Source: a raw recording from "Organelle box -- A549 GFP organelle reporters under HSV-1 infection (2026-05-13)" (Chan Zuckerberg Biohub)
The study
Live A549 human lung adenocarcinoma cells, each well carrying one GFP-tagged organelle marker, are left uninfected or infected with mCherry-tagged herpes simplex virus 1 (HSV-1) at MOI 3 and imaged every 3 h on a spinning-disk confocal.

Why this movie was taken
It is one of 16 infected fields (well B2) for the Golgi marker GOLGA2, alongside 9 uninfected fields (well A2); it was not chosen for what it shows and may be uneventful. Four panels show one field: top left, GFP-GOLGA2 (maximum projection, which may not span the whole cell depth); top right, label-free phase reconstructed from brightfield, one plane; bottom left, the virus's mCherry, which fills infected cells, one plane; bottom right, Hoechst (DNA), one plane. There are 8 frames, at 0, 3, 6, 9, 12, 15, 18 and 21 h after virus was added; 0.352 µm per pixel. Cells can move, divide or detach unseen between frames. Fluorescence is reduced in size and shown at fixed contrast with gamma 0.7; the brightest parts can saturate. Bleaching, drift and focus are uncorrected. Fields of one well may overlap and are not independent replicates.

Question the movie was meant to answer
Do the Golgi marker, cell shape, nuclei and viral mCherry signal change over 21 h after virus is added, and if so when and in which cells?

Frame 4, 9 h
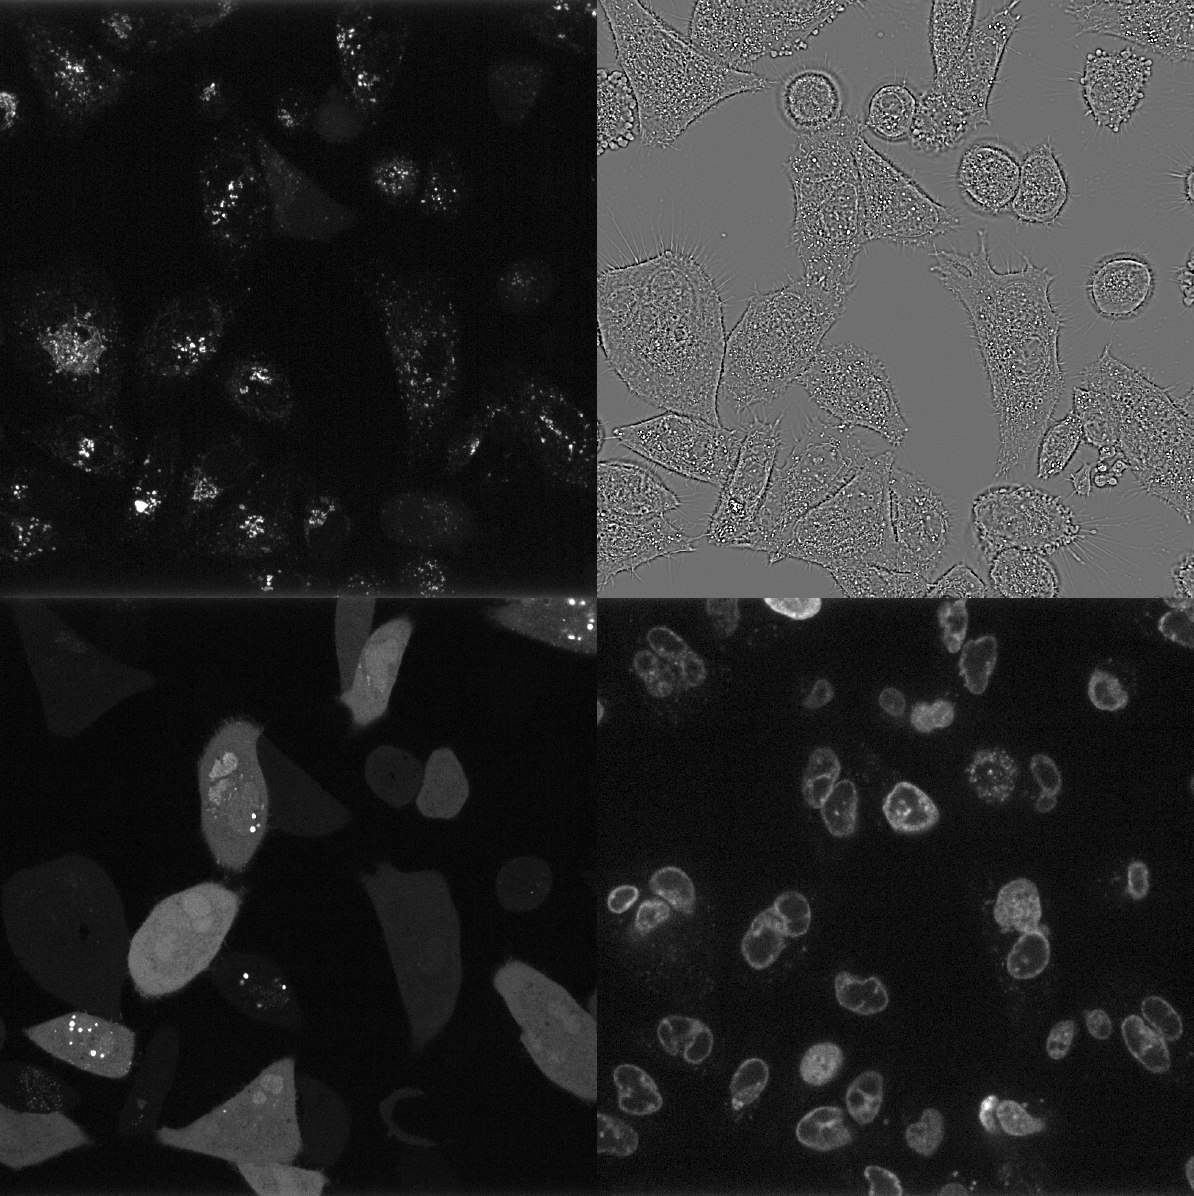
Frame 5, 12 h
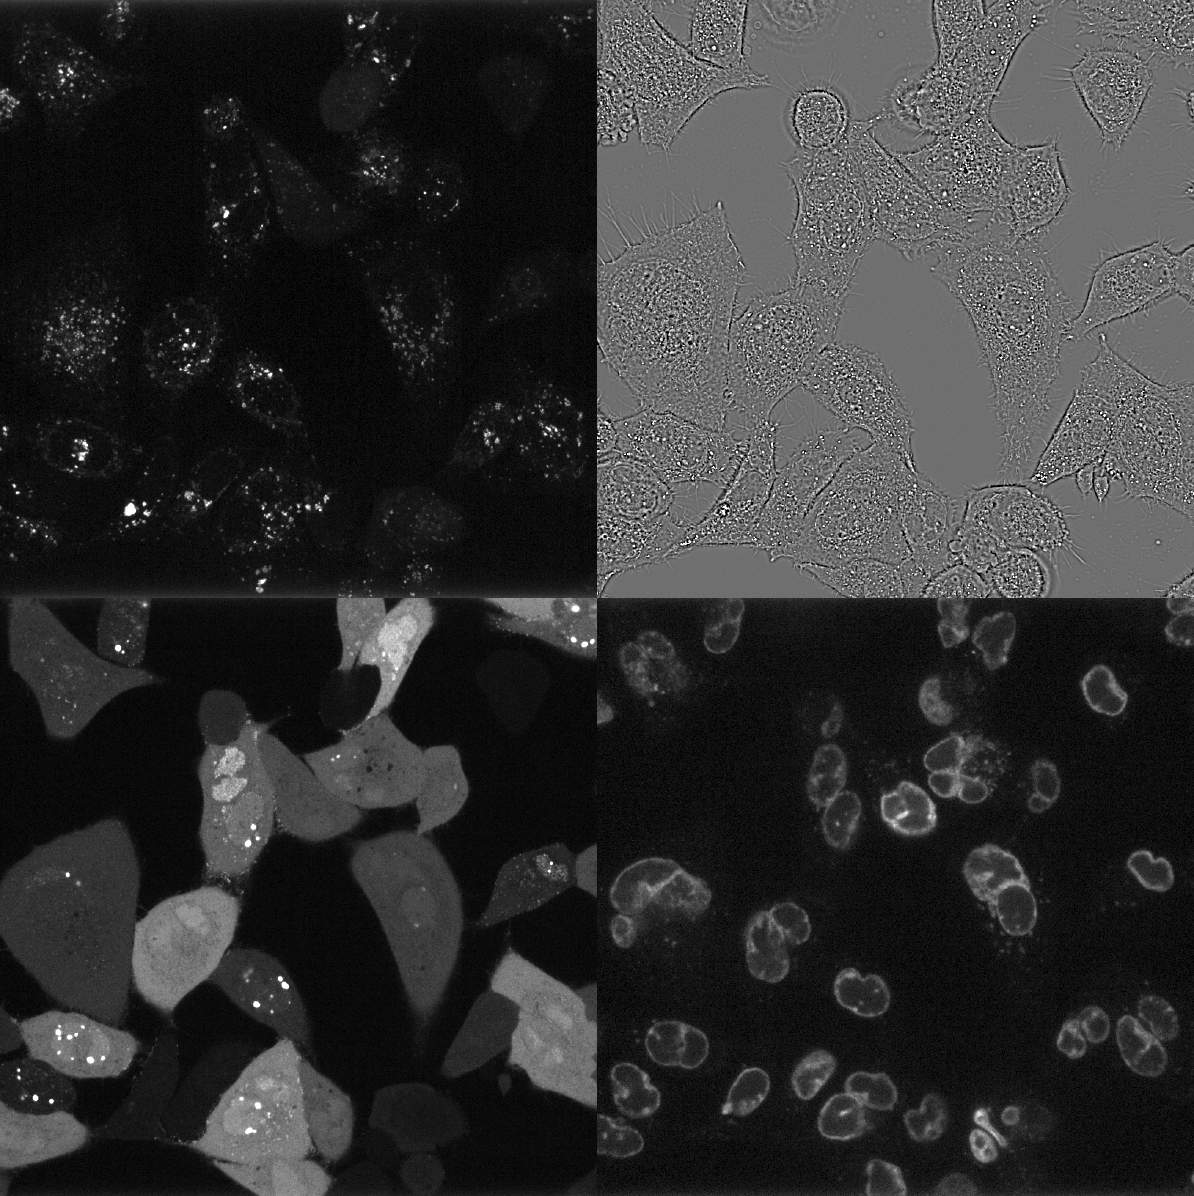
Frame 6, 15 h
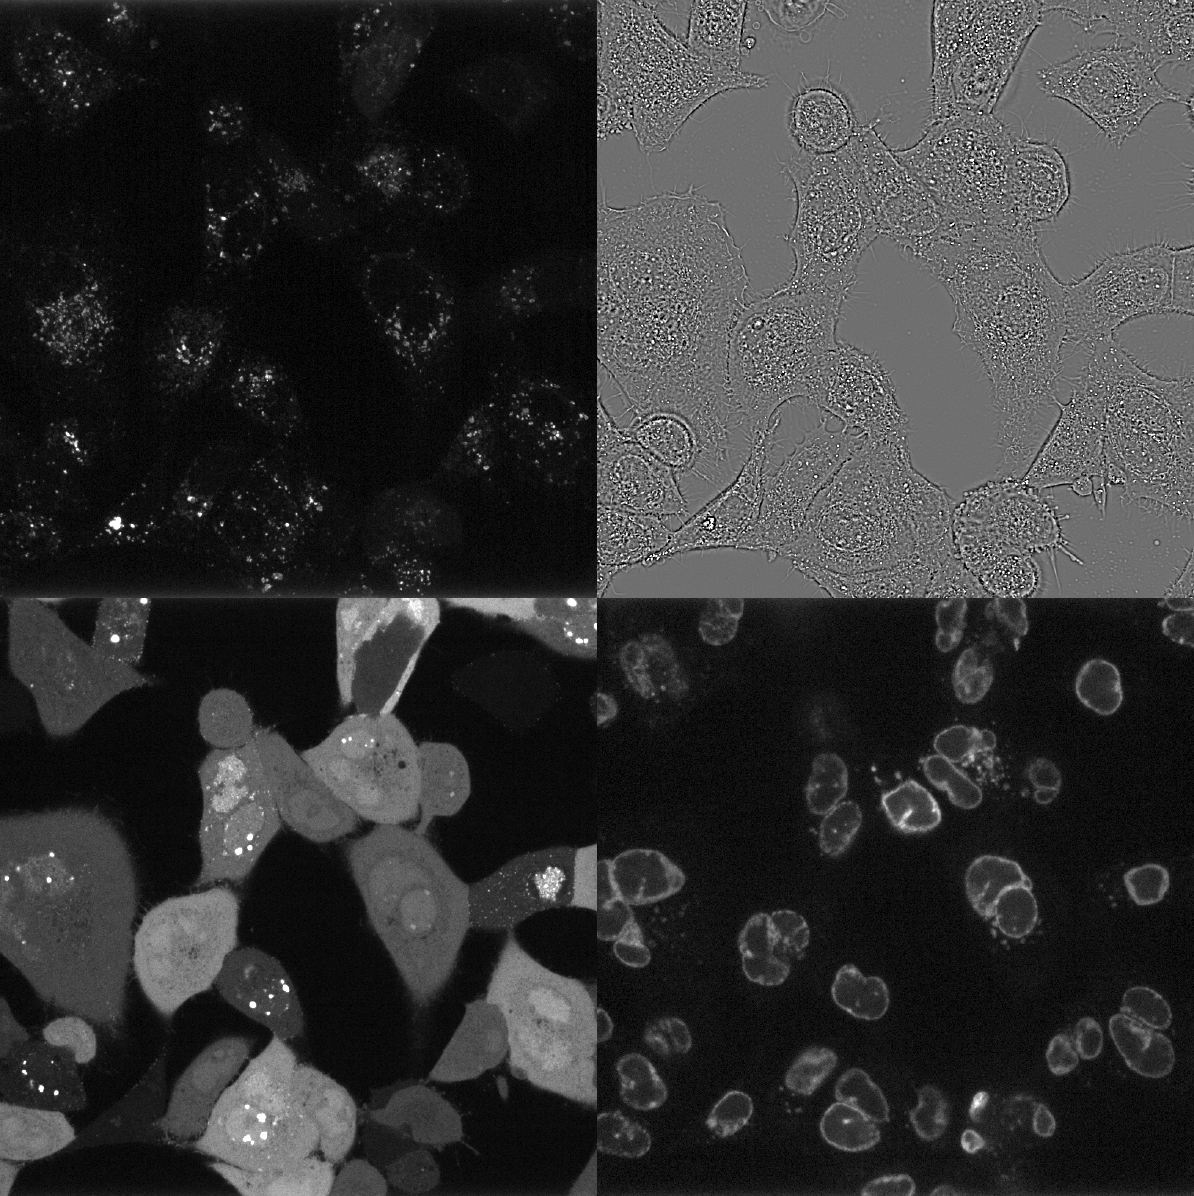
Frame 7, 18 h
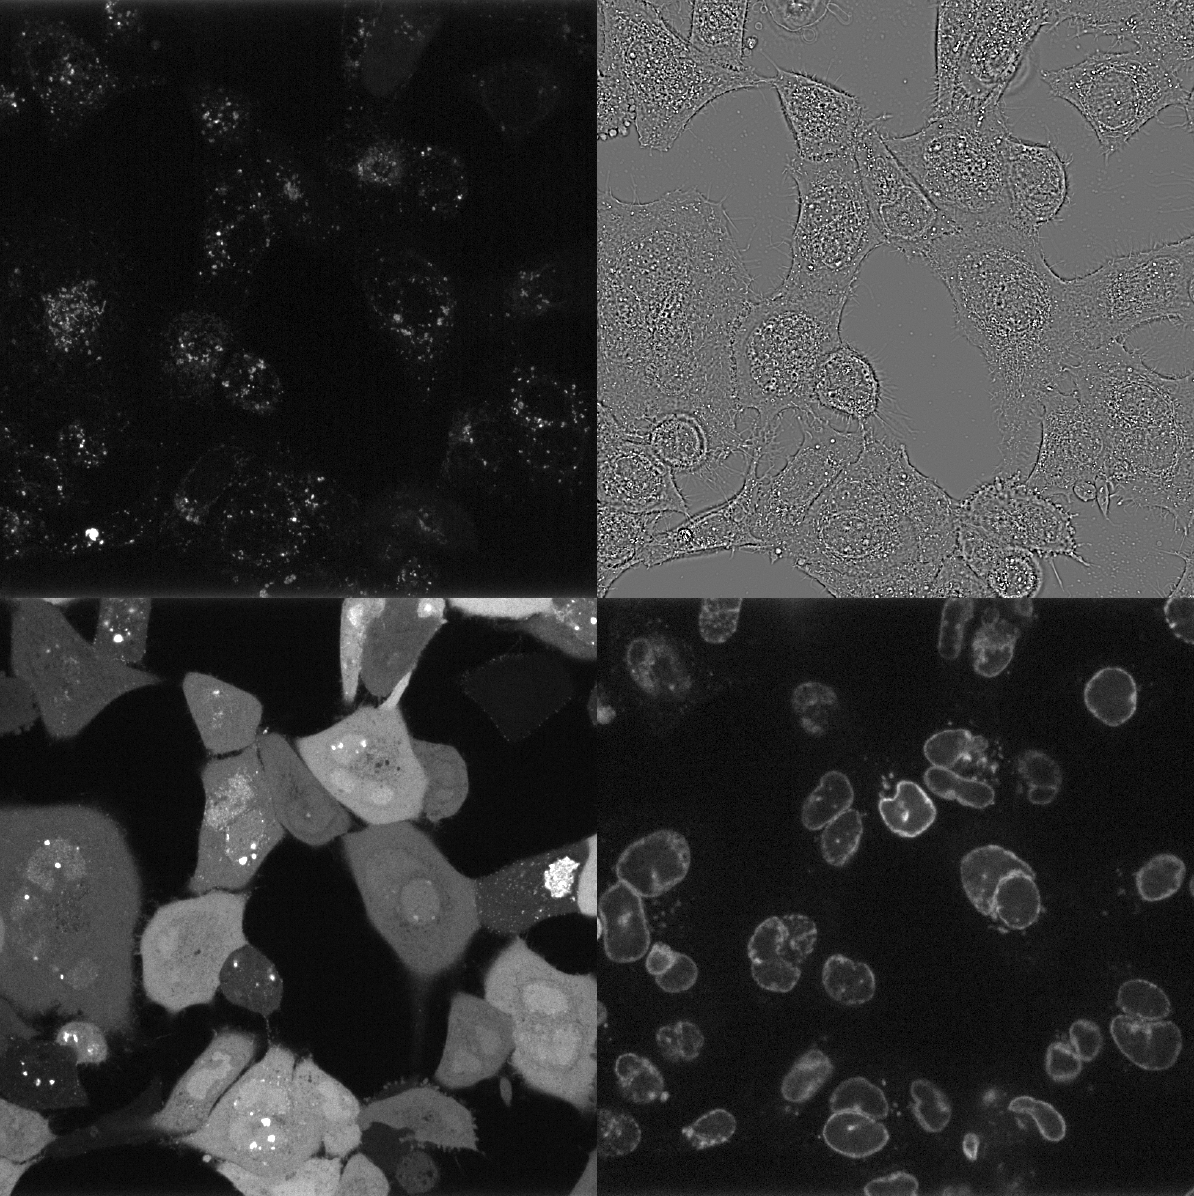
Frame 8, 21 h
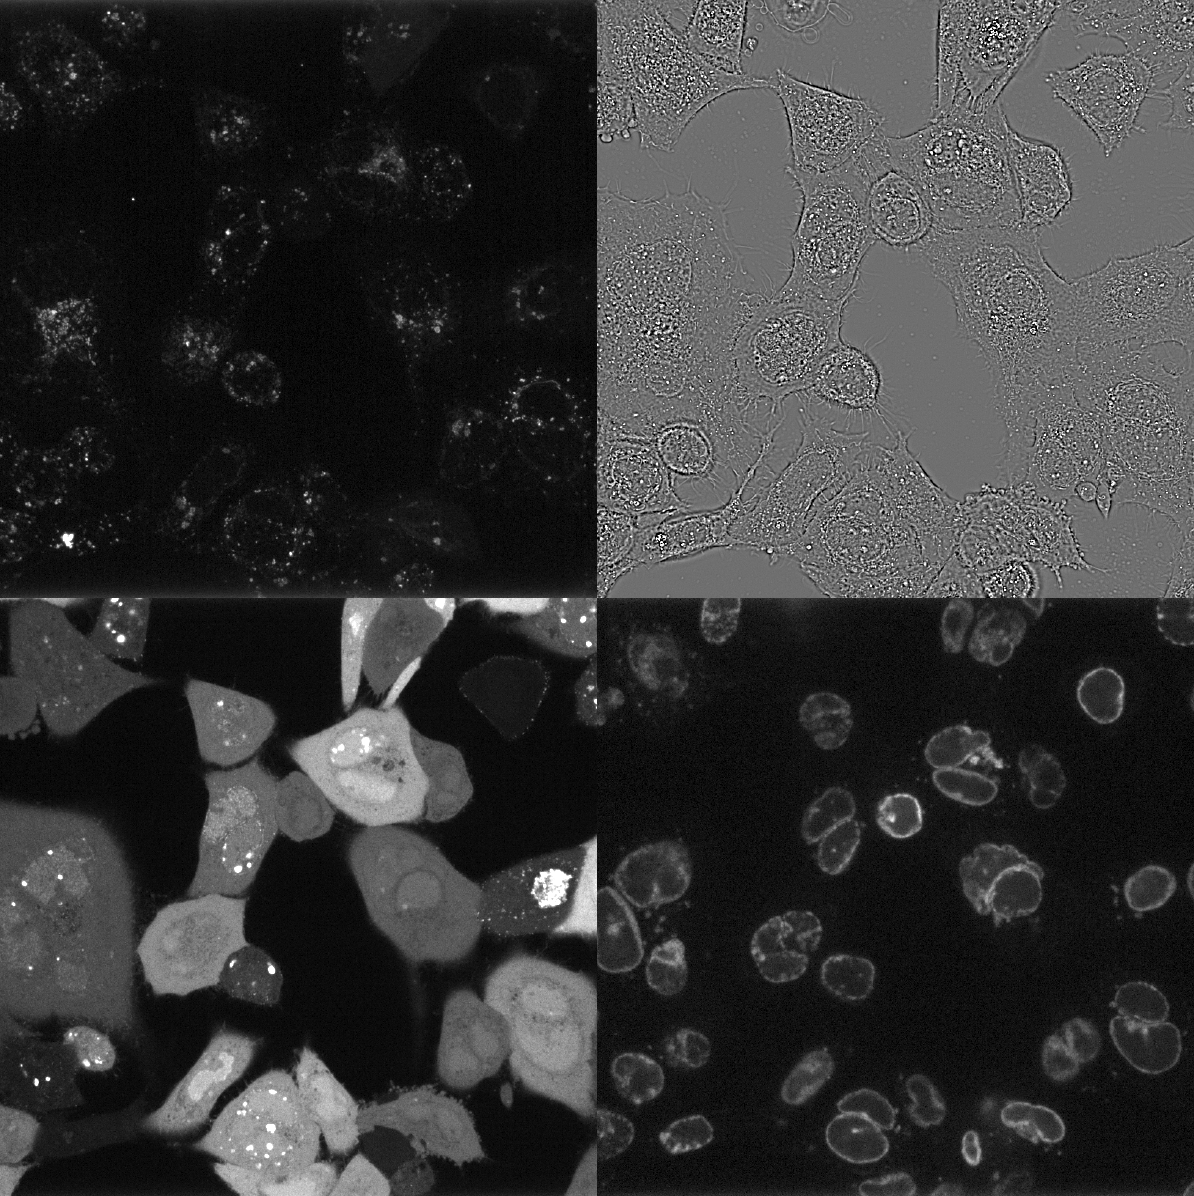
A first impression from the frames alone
Two nuclei in one infected cell differ in how mCherry is organised, and the dense domains later become granular. Seen: at 9 h the upper nucleus holds two sharply bounded, intense mCherry domains. The lower nucleus, in what looks like the same cytoplasm, has mostly diffuse signal with a few bright puncta. The domains persist at 12 h, look more granular at 15 h and form a diffuse granular patch by 18-21 h, while the lower nucleus never develops comparable domains. Known: HSV-1 replication compartments grow and merge within each nucleus. Inference: soluble viral and reporter proteins should reach both nuclei, so the difference suggests nucleus-specific events, such as the number of genomes that arrived, silencing of those genomes, or different chromatin states. The loss of sharp edges could mark a switch from replication to assembly, or nuclear disorganisation. Focus differences between the nuclei are the main alternative.

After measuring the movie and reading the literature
Nuclei of two merged herpes-infected cells look different
In one herpes-infected cell, two nuclei hold a red viral reporter in different patterns for hours, and they had been about 30 µm apart, each with its own Golgi, until they came together between 3 and 6 hours, probably because two cells merged; why the patterns differ is not known.

Two tests limit this report. Stage does not predict which of two nuclei is brighter: the less-marginated nucleus was brighter in 7 of 19 pairs, dimmer in 11, tied in 1. And membrane continuity cannot be tested, because there is no membrane marker or mCherry z-stack.

The observation itself holds in the one cell described. At 9 h the upper nucleus has two mCherry domains (45 and 23 µm²) either side of a chromatin band; the lower is nearly diffuse with a few very bright round bodies. Median nuclear/cytoplasmic mCherry is 1.62 against 1.23 at 9 h and 1.99 against 1.27 at 12 h. Hoechst rims are equally sharp, so a gross focus difference is unlikely. Gamma was inverted; both channels are single planes, so projection cannot have made the domains, though domains at another depth could be missed.

Two parts need correcting. The domains do not become granular: they are textured from 9 h and lose contrast and edges as they merge. The lower nucleus is not inactive: its chromatin is cleared to the rim by 6 h, and total nuclear mCherry is nearly equal by 18-21 h, with the lower nucleus's value a floor because of saturation.

The history was missed. The nuclei are 27.8 and 30.2 µm apart at 0 and 3 h, each with its own Golgi, and 12 µm apart inside one evenly red body at 6 h. Cell fusion is the simplest inference (about 75%). The same sequence was seen in 6 of 9 multi-nucleus cells followed, selected by eye; three could not be traced. Nuclear pairs closed from over 24 to under 18 µm 16 times per 303 nucleus-steps between 3 and 9 h in four infected movies and 0 per 117 in two uninfected ones, but the rates at 0-3 h were alike (4/162, 2/59), and closing is not proof of fusion. All are fields of one well per condition.

So the nuclei need not have shared a cytoplasm when virus arrived, which weakens the first reader's premise. The cause of the difference remains untested: separate infection histories, genome number and silencing are all open. Sister nuclei are usually more alike than nuclei of different cells (ICC 0.64-0.81), and this cell is an outlier in domain fraction.

The nearest opened paper, PMC5671993, shows HSV-1 reporter onset differing by over 3 h between cells. Compartment merging is known (PMC6546242), and the round bodies may be tag aggregates (PMC3432071). What is left as new is unequal nuclei within an apparently fused cell; my searches found no such report, but covered only open titles and abstracts.

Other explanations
1. Different number of viral genomes per nucleus, or silencing (first reader). Seen for it: unequal nuclei. Against: L is not silent, its chromatin clears early. Untested, no genome label; about 35% as the cause of the difference, and compatible with fusion.
2. Two overlapping or tightly pressed cells, no fusion. For: no membrane marker, single-plane mCherry, 3 h gaps; nuclear crowding may rise as cells contract. Against: no internal edge in mCherry from 6 to 21 h while neighbours keep distinct levels; even cytoplasm. About 20%.
3. Focus or sampling depth. mCherry and Hoechst are single planes, so domains elsewhere in L could be missed. Against: equal Hoechst-rim sharpness, pattern lasting five frames. About 5% as the full cause.
4. Tag aggregation for L's round bodies. PMC3432071 reports nuclear aggregates of tagged VP26 that depend on tag and infection progress; the construct here is not named. Open; compatible with the rest.
5. Stage difference alone sets which nucleus is bright. Tested, not supported: 7 of 19 for, 11 against.

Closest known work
Nearest opened: PMC5671993 (passages read). HSV-1 mCherry reporter onset differs by more than 3 h between cells at MOI 5. Same: cells of one culture are out of step. Differs: single cells, no shared cytoplasm. Left as new: unequal nuclei seen inside one apparently fused cell.
PMC6546242 (passages read): compartments grow, move and coalesce; viral proteins may spread between compartments of one nucleus. Differs: no two-nucleus comparison in passages read.
PMC3432071 (passages read): tagged VP26 nuclear aggregates. Differs: construct here unknown.
PMC7948757 (passages read): staged reporter HSV-1 in single cells.
PMC9431706 (opened, no match for binucleate terms).
PMC13556964 (opened, only a reference matched): syncytium-forming HSV-1 review.
PMC1779275 (not opened, abstract): syncytial strain, fusion-from-without.

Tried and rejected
Laggard-is-brighter rule: 7 of 19 for, 11 against, 1 tie. Six joinings: results depend on median or mean and on time; 6 h stage could not be measured for other2 pair A (segmentation failed) and is poor for pair B (area 402 px). In o3 16/17 a small disc gave laggard 1.56 versus 1.25 at 12 h, but the whole-nucleus median gave 1.17 versus 1.21.
Sister nuclei are usually alike: median log2 N/C difference 0.133 within versus 0.231 between cells, ICC 0.64-0.81. The target is largest of 19 in domain-fraction difference, third in N/C, seventh in granularity. Pairs hand-picked; three come from one syncytium.
Static crowding test: inconclusive. Dynamic closing test: infected 16/303 versus 0/117 at 3-9 h; no difference at 0-3 h. 
'Becomes granular': measured, not supported. 
Could processing have made it? mCherry and Hoechst are single planes, not projections, so projection cannot create the domains; one plane can hide domains. GFP is a maximum projection, so Golgi masses may overlap in z. Gamma was inverted before measuring; saturation lowers L. 3 h gaps hide the fusion moment.

